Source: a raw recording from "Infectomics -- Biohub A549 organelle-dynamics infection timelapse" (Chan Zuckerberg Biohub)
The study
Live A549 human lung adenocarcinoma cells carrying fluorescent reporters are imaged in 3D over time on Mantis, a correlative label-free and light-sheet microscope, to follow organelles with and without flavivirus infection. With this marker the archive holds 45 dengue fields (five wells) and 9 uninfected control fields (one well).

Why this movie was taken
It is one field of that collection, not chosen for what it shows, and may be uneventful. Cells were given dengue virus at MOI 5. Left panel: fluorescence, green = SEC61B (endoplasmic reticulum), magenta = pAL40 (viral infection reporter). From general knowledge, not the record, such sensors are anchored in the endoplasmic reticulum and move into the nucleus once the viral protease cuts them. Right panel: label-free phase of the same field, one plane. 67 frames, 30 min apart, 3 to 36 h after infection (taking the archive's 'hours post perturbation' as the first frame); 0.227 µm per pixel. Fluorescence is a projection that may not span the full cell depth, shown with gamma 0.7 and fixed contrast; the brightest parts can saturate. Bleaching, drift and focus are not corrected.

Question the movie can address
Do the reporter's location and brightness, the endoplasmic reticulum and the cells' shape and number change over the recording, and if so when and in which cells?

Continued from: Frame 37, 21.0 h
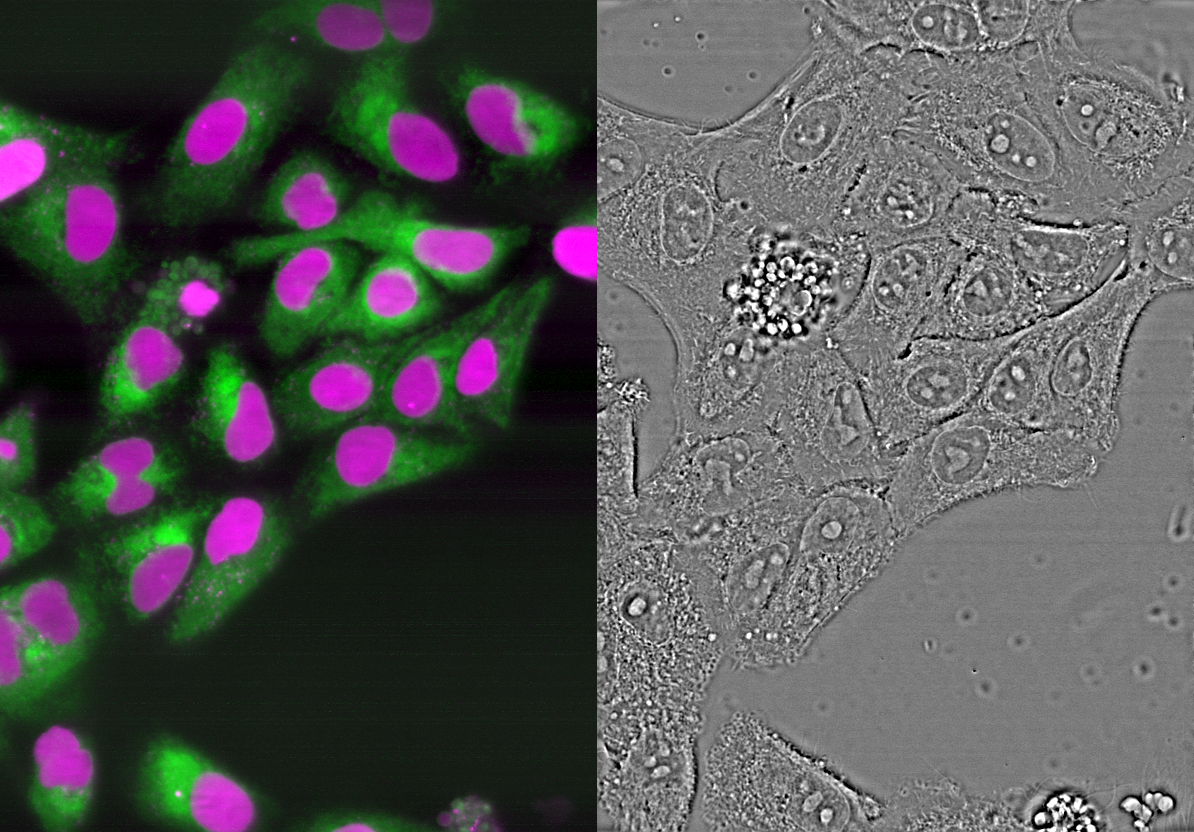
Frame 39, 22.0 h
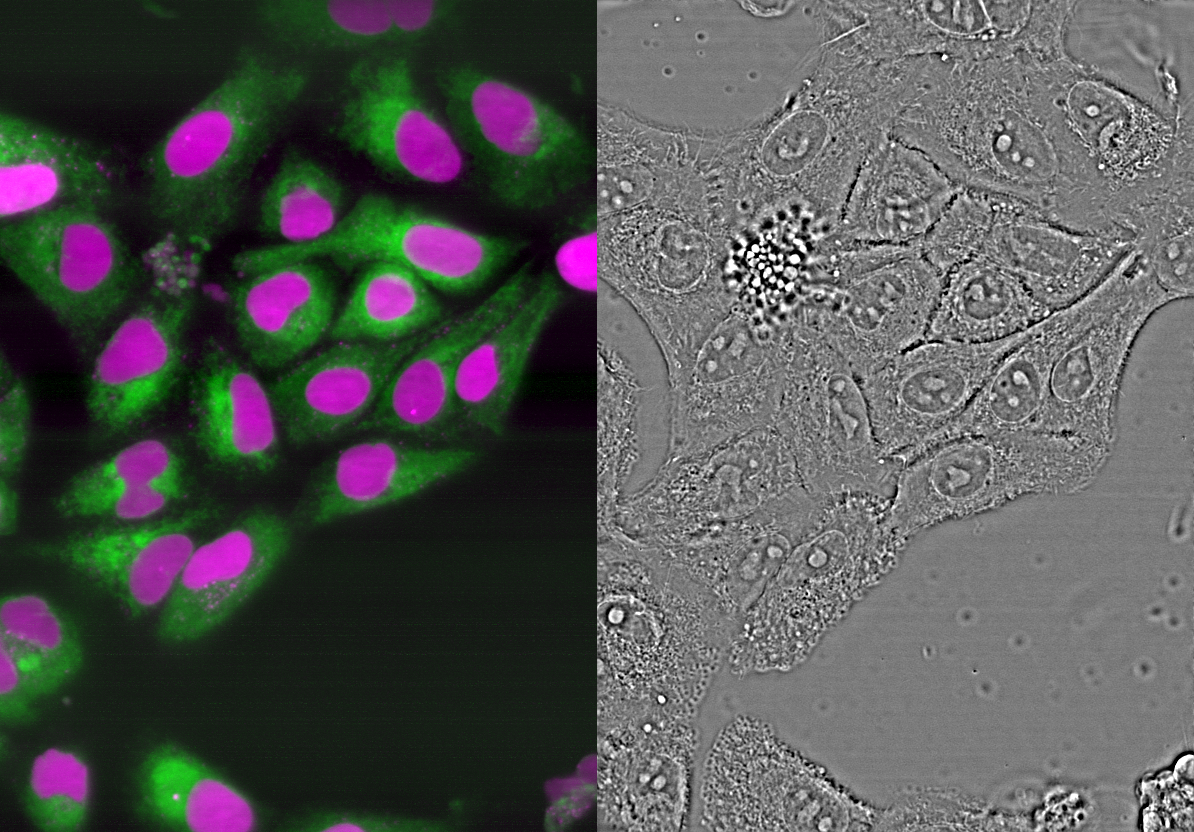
The dead reporter-rich cell now enters a late stage of disassembly. Its compact pAL40 mass is gone by 21.5 h, while a shell of dim SEC61B-bearing vesicles remains, still strongly granular in phase. The membrane has probably become leaky and let soluble, cleaved reporter escape (secondary necrosis), although the mass could have detached or left the projected depth; a small pAL40 fragment lies just beside the remains at 22.0 h. No neighbour visibly engulfs the remains, and the ER-filled process of the strong-SEC61B cell persists without closing over them.

Adjacent survivors keep smooth, pAL40-filled nuclei, so this death does not spread at once. The formerly heart-shaped nucleus becomes broader and oval with its ER patch beneath it, while the upper-right nucleus loses much of its indentation as its ER patch disperses. The two-lobed nucleus, by contrast, stays pinched around its ER. In the lower-left two-nucleus cell, the broad ER patch shrinks and leaves a compact, bright SEC61B globule between the nuclei by 22.0 h, possibly an ER whorl or swollen membrane.

The edge cell that pulled out of view at the lower right probably accounts for the blebbed mass that appears there by 21.5 h, still rich in pAL40. No cell in view visibly divides.

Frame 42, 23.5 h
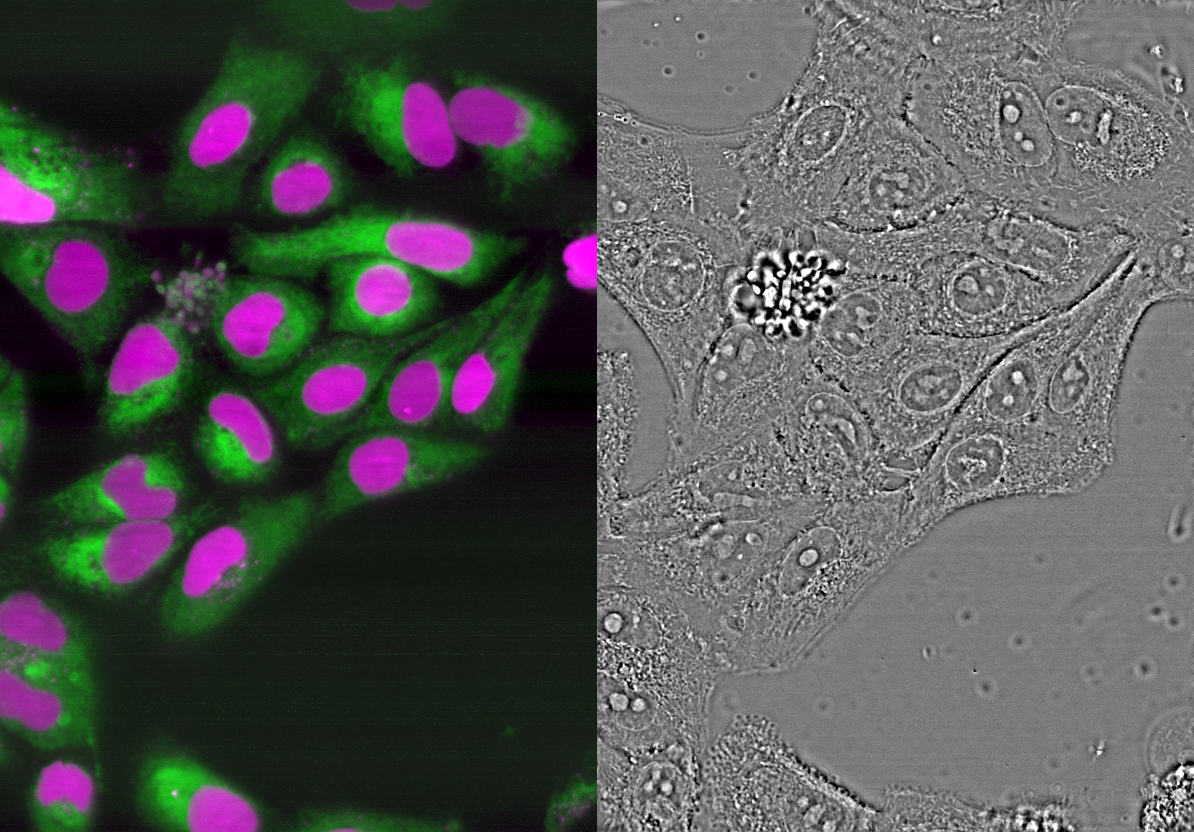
Most of the island survives with pAL40 already concentrated in its nuclei, so this stretch shows mechanical remodelling more than new reporter release. The two-lobed nucleus holds a narrow waist between SEC61B-dense patches through 22.5 h, then its link widens by 23.0 h into a broad V-shape. Below the dying cell's former site, an elongated nucleus does the reverse, curving around its ER patch. The upper-right nucleus is notched on the side away from its ER by 22.5-23.0 h and smoother by 23.5 h. Such reversals suggest that nuclei yield to shifting forces, in some cells probably from compact ER or unlabelled cytoskeleton, rather than collapsing irreversibly; this last notch shows that a dense patch is not always needed. More SEC61B globules appear in the lower-left two-nucleus cell.

The blebbed edge cell at the lower right loses most of its pAL40 between 22.0 and 22.5 h yet keeps SEC61B. A large, phase-clear balloon swells from it at the same time, with a trace of pAL40 inside. Water entry and leakage of soluble reporter through a failing membrane, as in secondary necrosis, would explain both. The first island death's vesicle cluster persists uncleared, and its detached pAL40 fragment is gone by 22.5 h. No new death or division is visible.

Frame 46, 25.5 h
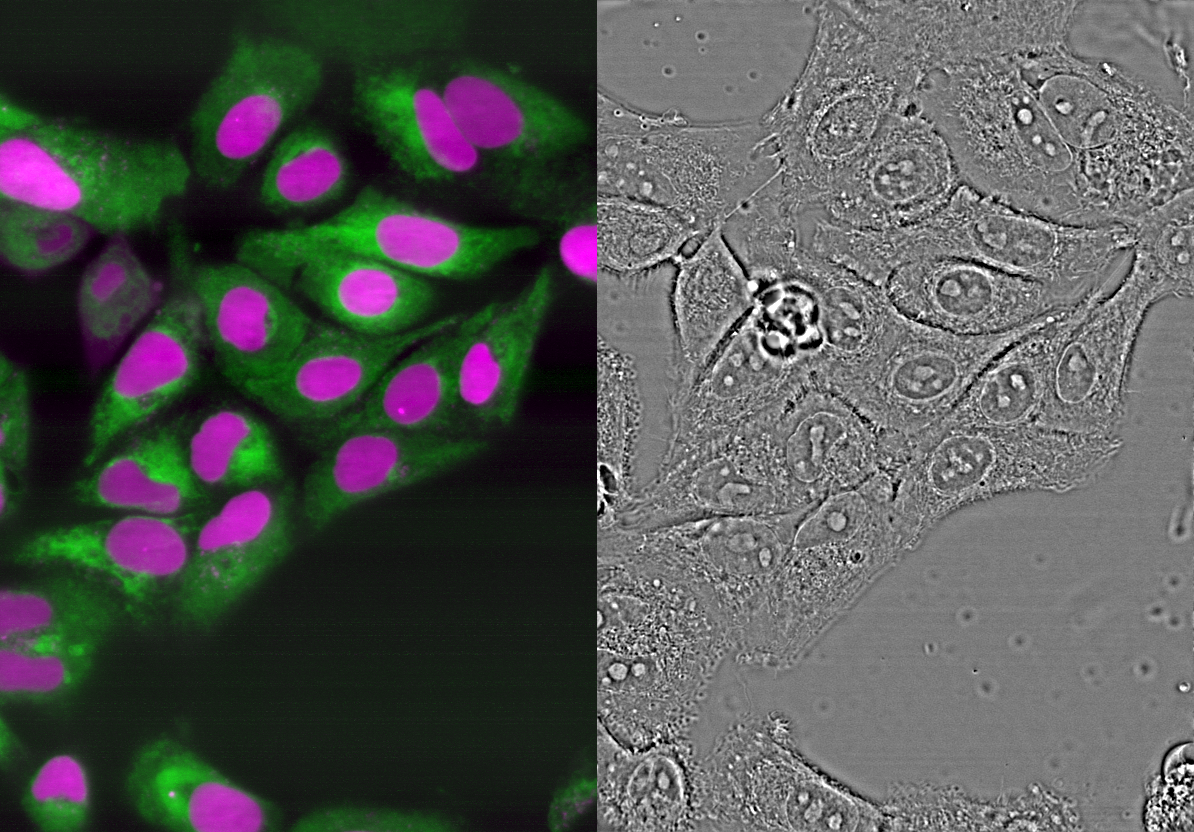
Cells with apparent viral protease activity can still divide at about 25 h. The cell to the left of the first death keeps a round pAL40-filled nucleus through 24.5 h. By 25.0 h pAL40 has spread through its cytoplasm and SEC61B forms a coarse network around an irregular nuclear region, consistent with nuclear envelope breakdown. The cell stays angular, so mitotic rounding looks incomplete, perhaps because it is still adhesive. Two bodies with small, dim pAL40 nuclei lie in its place by 25.5 h, as expected of daughters beginning re-import.

The dead cell's fine vesicles merge or condense into a few large phase-bright bodies and lose nearly all SEC61B by 25.0 h. Membrane rupture and protein loss could explain this; uptake by neighbours is possible but not visible. The cell above the dividing one spreads an ER-filled front toward the space.

The curved nucleus and its ER patch turn together, while the V-shaped nucleus broadens into a kidney shape, so their coupling persists. No new death is visible.

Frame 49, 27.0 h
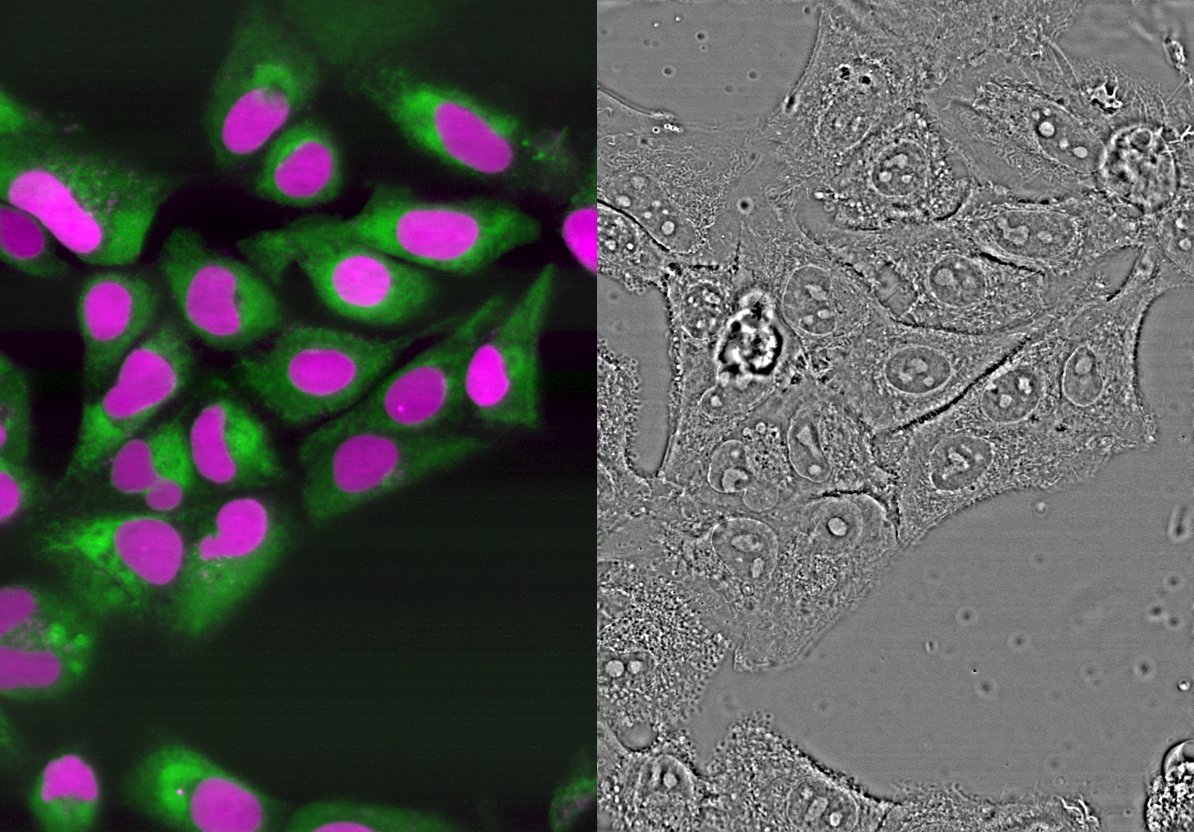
A second cell within the island now dies, faster than the first. The right-hand cell of the upper-right pair is spread with an intact oval nucleus at 25.5 h. By 26.0 h it has collapsed into SEC61B-bearing blebs around a dim pAL40 crescent, and by 26.5 h pAL40 is nearly gone, leaving a fading vesicular ghost. Apoptosis with rapid membrane failure is likely, though lytic death is possible. Its nucleus was dimmer than its partner's, so reporter overload alone is a weak explanation. The partner survives, its nucleus broadening toward the vacated space.

The pair born by 25.5 h refills its nuclei with pAL40 by 26.0 h, as expected of rapid re-import. One daughter settles beside the first cell's remains; the other, with a dimmer nucleus, moves to the left edge.

Nuclear deformation sharpens in the lower cluster. The kidney-shaped nucleus pinches beside its ER patch, leaving a small round lobe on a thin or hidden link; its neighbours become crescent- and hook-shaped. In the lower-left two-nucleus cell, the SEC61B globules persist and some now look ring-like, compatible with ER whorls or swollen membrane.

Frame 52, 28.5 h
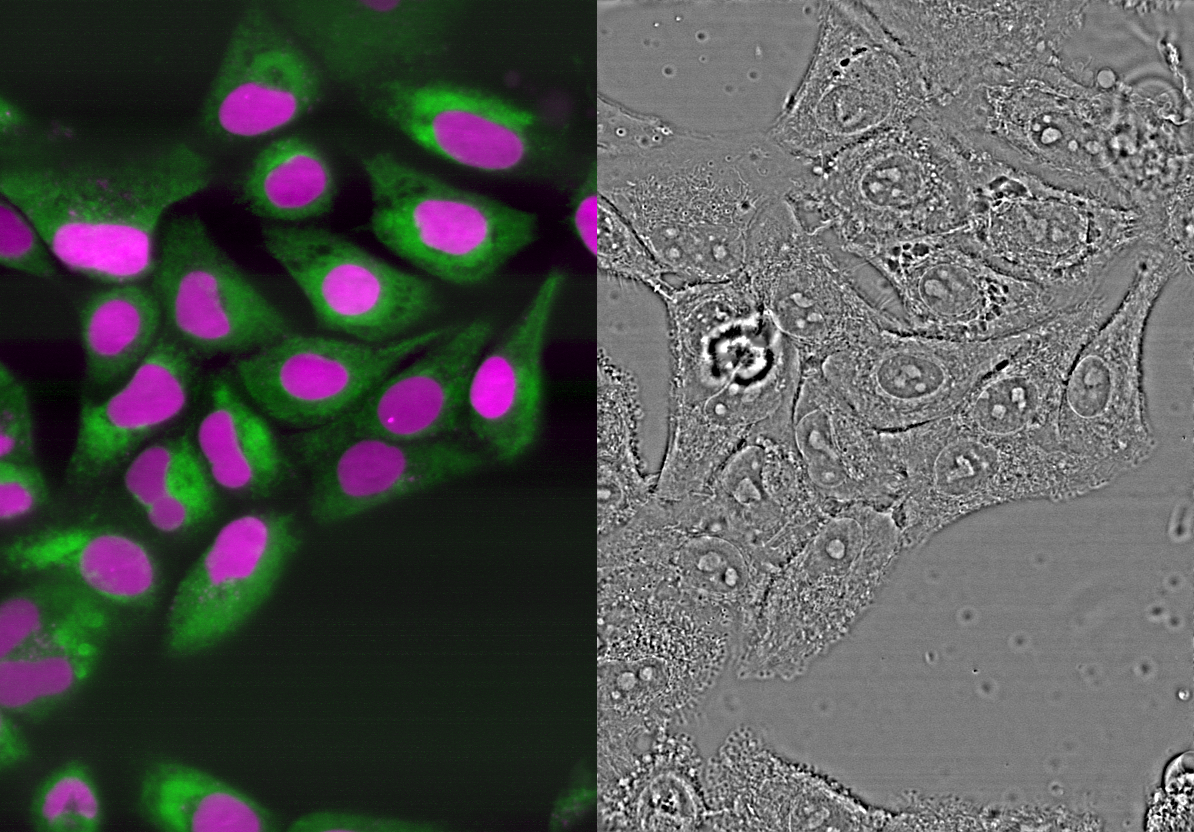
The two strong-SEC61B sisters, born at about 8 h and now side by side in the upper island, begin to vacuolate, more extensively than the small, transient vacuoles seen in other cells at 12-17 h. Small vesicles line part of the lower sister by 28.0 h. By 28.5 h both hold clusters of phase-visible vacuoles matching SEC61B-poor holes in their cytoplasm, and the upper nucleus is dented. Swollen endosomes, lysosomes or macropinosomes would exclude ER like this. Dilated ER is possible, as paraptosis-like vacuoles are reported in Zika-infected neural progenitors (PMC9555206), but should leave SEC61B rims, which are not clear here. Vacuoles also form in cells of uninfected fields, so they are not by themselves a sign of infection. Both sisters stay spread with pAL40-filled nuclei. Their shared lineage may explain the near-synchrony.

In the lower cluster, the hook-shaped nucleus becomes a smooth oval by 28.0 h, while its neighbour keeps its small lobe beside dense ER. At the lower edge, another nucleus folds into a horseshoe by 28.5 h. The second island death's rounded ghost collapses into granular remnants by 27.5 h. No new division or death is visible.

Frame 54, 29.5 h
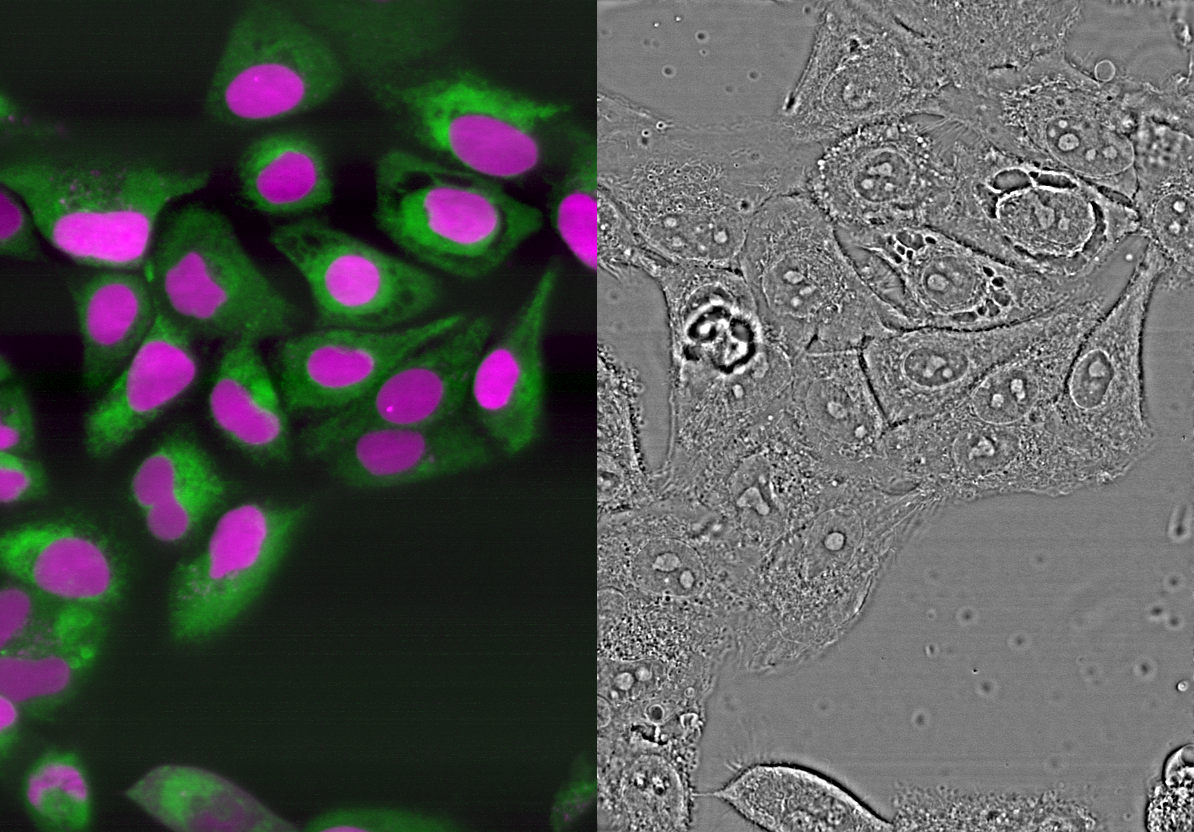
The two vacuolating sisters progress quickly, especially the upper one. Its scattered vacuoles become long compartments that nearly encircle the nucleus by 29.5 h, leaving a SEC61B-poor moat between perinuclear and peripheral ER. Fusion and swelling of endosomes, lysosomes or macropinosomes would fit; dilated ER remains possible but still lacks clear SEC61B rims. In the lower cell, vacuoles enlarge at both ends of the nucleus. Both nuclei retain pAL40, so their envelopes still hold soluble reporter, and neither cell rounds up or blebs. The cell with the horseshoe nucleus at the lower edge also gains a few phase-dark vacuoles.

Beside it, a spread cell with a pAL40-filled nucleus at 29.0 h contracts into a thick spindle by 29.5 h, while pAL40 spreads through its cytoplasm and its nuclear region dims. Nuclear envelope breakdown at mitotic entry is likely, given the earlier divisions, but envelope failure in a dying cell is not excluded.

In the lower cluster, the pinched nucleus's small lobe enlarges and its link widens, another partial reversal beside persistent dense ER.

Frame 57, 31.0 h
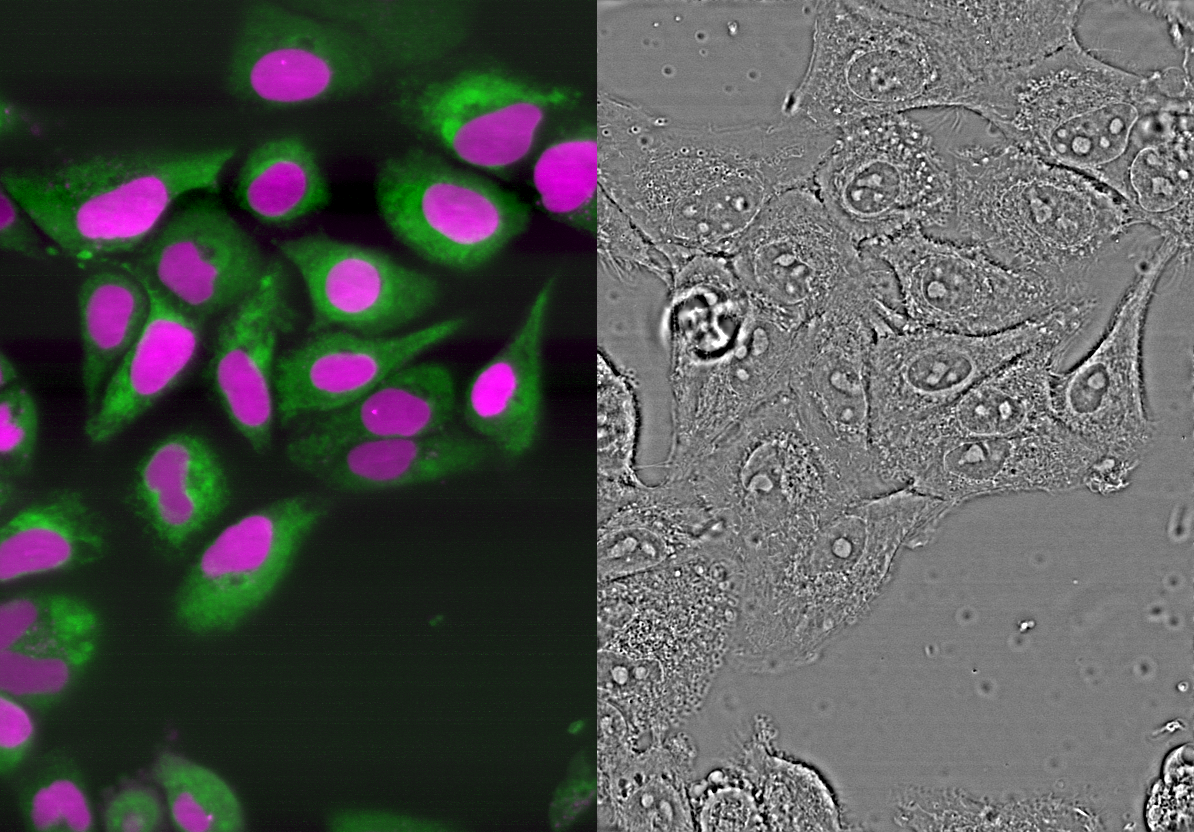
The vacuolating sisters recover. In the upper cell the moat around the nucleus is still present at 30.0 h, but by 30.5 h SEC61B-bearing cytoplasm has largely refilled it; the lower cell's vacuoles shrink more slowly and are gone by 31.0 h. Both cells keep smooth, pAL40-filled nuclei. Such quick reversal favours swollen endosomes or macropinosomes losing fluid, or fusing with the plasma membrane, over progressive paraptosis-like ER dilation.

The lower-edge cell was indeed entering mitosis. It rounds up on retraction fibres at 30.0 h with pAL40 spread through it, and two bodies appear by 30.5 h, clearly unequal at about 10 and 14 µm across, with blebs on the smaller. By 31.0 h the larger daughter is respreading with pAL40 concentrated in its nucleus; the smaller stays rounded, granular and dim beside faint reporter debris, so it may be delayed or failing.

In the lower cluster, the pinched nucleus merges into a kidney shape around dense ER. The right-edge cell retracts into a narrower spindle, opening a gap beside its neighbours.

